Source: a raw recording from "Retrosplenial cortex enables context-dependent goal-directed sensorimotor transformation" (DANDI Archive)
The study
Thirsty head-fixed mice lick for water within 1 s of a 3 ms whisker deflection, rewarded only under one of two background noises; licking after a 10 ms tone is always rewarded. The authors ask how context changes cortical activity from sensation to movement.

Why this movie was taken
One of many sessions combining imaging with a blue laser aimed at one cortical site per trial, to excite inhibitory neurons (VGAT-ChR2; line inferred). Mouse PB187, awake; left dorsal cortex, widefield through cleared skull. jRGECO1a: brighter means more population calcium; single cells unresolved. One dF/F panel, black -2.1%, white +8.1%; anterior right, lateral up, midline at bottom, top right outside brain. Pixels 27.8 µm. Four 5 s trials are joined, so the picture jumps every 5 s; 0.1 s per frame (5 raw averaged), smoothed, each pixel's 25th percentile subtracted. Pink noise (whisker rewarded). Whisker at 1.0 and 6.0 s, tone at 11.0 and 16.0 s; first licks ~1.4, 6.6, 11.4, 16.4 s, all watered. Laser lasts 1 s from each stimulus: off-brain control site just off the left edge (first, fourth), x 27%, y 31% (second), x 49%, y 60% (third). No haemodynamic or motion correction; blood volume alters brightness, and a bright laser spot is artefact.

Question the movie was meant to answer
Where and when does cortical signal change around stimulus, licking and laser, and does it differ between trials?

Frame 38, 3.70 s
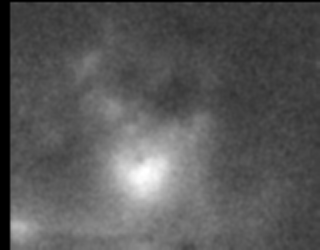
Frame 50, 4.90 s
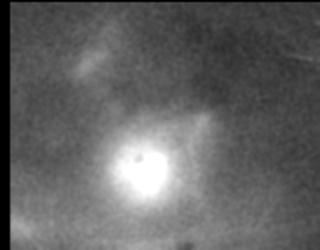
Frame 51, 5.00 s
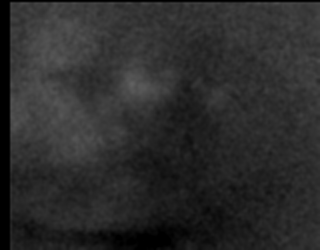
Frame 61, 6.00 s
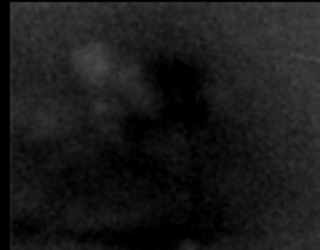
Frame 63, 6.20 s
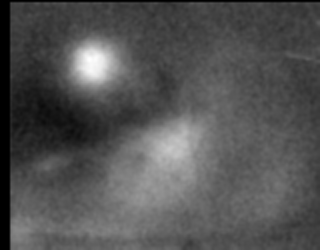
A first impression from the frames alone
An island of frontal-medial cortex stays dim inside an active arc in all four trials. Seen: a dim patch at about the same place is encircled by activity at 1.7-2.2, 6.8, 11.3-11.9 and 16.4 s. It is darkest in trial 3. The notes read that low mainly as suppression flanking the central laser, yet a weaker hole is there without that laser. Inference: a motor or cingulate territory is left out of, or inhibited during, licking, and the laser deepens an existing gap. A large vessel or weaker indicator expression could also make it.

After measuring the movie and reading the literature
Frontal patch brightens less around cued licks
In one mouse, a frontal cortex patch about a millimetre wide brightened less than the arc around it in all 8 cued lick trials examined, usually from before the first recorded lick, and the cause is not established.

First, what is missing: no resting fluorescence, non-calcium control, whisker tracking or registered average was available, so the cause is untested.

When this thirsty mouse hears or feels a cue and licks, much of its frontal cortex brightens. The first reader saw a patch left dimmer inside the bright arc. It is there: in 4 of 4 trials the arc exceeds it by 0.61-1.09% dF/F, against at most 0.45 at rest. Its place is steady in three trials and shifted about 0.4 mm in the third. With fixed regions, the ring is clear in only two of four.

In trials 1 and 4 the patch first rises with the arc, then settles at about 70-90% of it, still above rest. Thus it does not stay dim throughout and is not pushed below rest with the off-brain laser.

The same mouse shows it in 4 of 4 further cued lick trials, three without any laser: 8 of 8 in all. Two no-lick trials lack a sustained deficit, though one frame reached 0.74. A second mouse shows no matching hole in 0 of 2 lick trials. Its simple arc-minus-patch difference is nevertheless positive, even in one no-lick trial (0.75), so that number alone does not identify a hole. The claim is limited to one mouse.

The timing narrows the idea further. In 6 of 8 trials the deficit appears before the first recorded lick, although jaw movement may start sooner. An early rise equal to the arc is present in 5 of 8; in three the patch lags from the start.

Three ordinary causes compete. Whisker-related motor cortex may be recruited less than surrounding orofacial areas; published coordinates place it near the patch, but the supplied landmark lies 0.7 mm away. Blood volume may shape it, since a vessel borders it and changes contrast. A fixed low gain is less likely because the ratio varies within trials, but quiet slopes in two of three movies (0.77, 0.81) do not exclude it. Averaging, smoothing, percentile subtraction and motion up to 0.8 px should not create a hole this wide.

The source paper focuses on the first 120 ms and describes a medial motor wave before orofacial areas; I found no mention of this later gap. Mayrhofer 2019 is nearest. What remains new is a description in one mouse, probably ordinary somatotopy with vascular shaping.

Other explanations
(a) Blood volume as main cause, about 30%. FOR: a branching vessel borders the patch and its contrast rises with the response (to 1.2 in main, 1.7-2.0 in rec_16214045); no correction; midline-side contrast lasts 1-2.4 at about 3 s; shape is mouse-specific; Esmaeili 2021 reports positive midline and frontal intrinsic signals in tdTomato mice, smaller than in RCaMP mice. AGAINST: onset within 0.3-0.5 s; later reversal in some trials. No tdTomato movie could be tested.
(b) Fixed low gain (expression, background, shading), about 12%. FOR: quiet slope of island on arc is 0.77, 0.97, 0.81 (main, rec_16214045, rec_16214073), so in main and rec_16214073 it resembles the lick ratio (noise lowers slopes); quiet SD is below N in 2 of 3 movies; trial 1 early and late residual shapes correlate 0.93. AGAINST: early or late ratios above 1; rec_16214045 quiet slope 0.97 against lick ratio 0.41-0.7; island/E slope 1.5-1.8. No resting image.
(c) Active inhibition, about 5%: signal stays above rest in control-laser trials; less drive and more inhibition are not separable.
(d) Laser alone: rejected, 3 of 3 trials without laser show it. Added suppression in trial 3 is untested (n=1).
(e) Motion or processing, about 3%: shifts at most 0.8 px.

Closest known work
Nearest: PMC6859494 (Mayrhofer 2019; opened by keyword). Same: wM1 and tjM1 are adjacent, distinct motor fields, and wM1 inactivation leaves lick hit rate unchanged. Differs: no lick-period widefield hole in the passages read. Left as new: only a description of this hole in one mouse.
PMC8285666 (Esmaeili 2021; opened by keyword): sequence wS1, wS2, wM1, wM2, ALM; tjM1 and ALM most critical in the response window; early suppression is orofacial. No island in the passages read.
PMC13313688 (source; opened): medial motor wave before orofacial areas.
PMC7332290 (opened by keyword): frontal and lateral motor activation in rewarded lick trials; no island in the passages read.
PMC13346651 (opened by keyword): wM2 and ALM spikes; no widefield match.
PMC5196025, PMC5798595: not opened, abstracts only: whisker motor cortex and map.

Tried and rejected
Laser as sole cause: rejected (3 of 3 trials without laser). Drop below rest: rejected in control-laser trials. Motion: shifts too small. Generality across mice: not supported (0 of 2 PB188 lick trials). Strict link to licking: not supported, deficit precedes the first recorded lick in 6 of 8. Expression gap: disfavoured, not excluded. Full encirclement: clear in 2 of 4 by fixed ROIs. Literature searches: no paper describing such an island found.

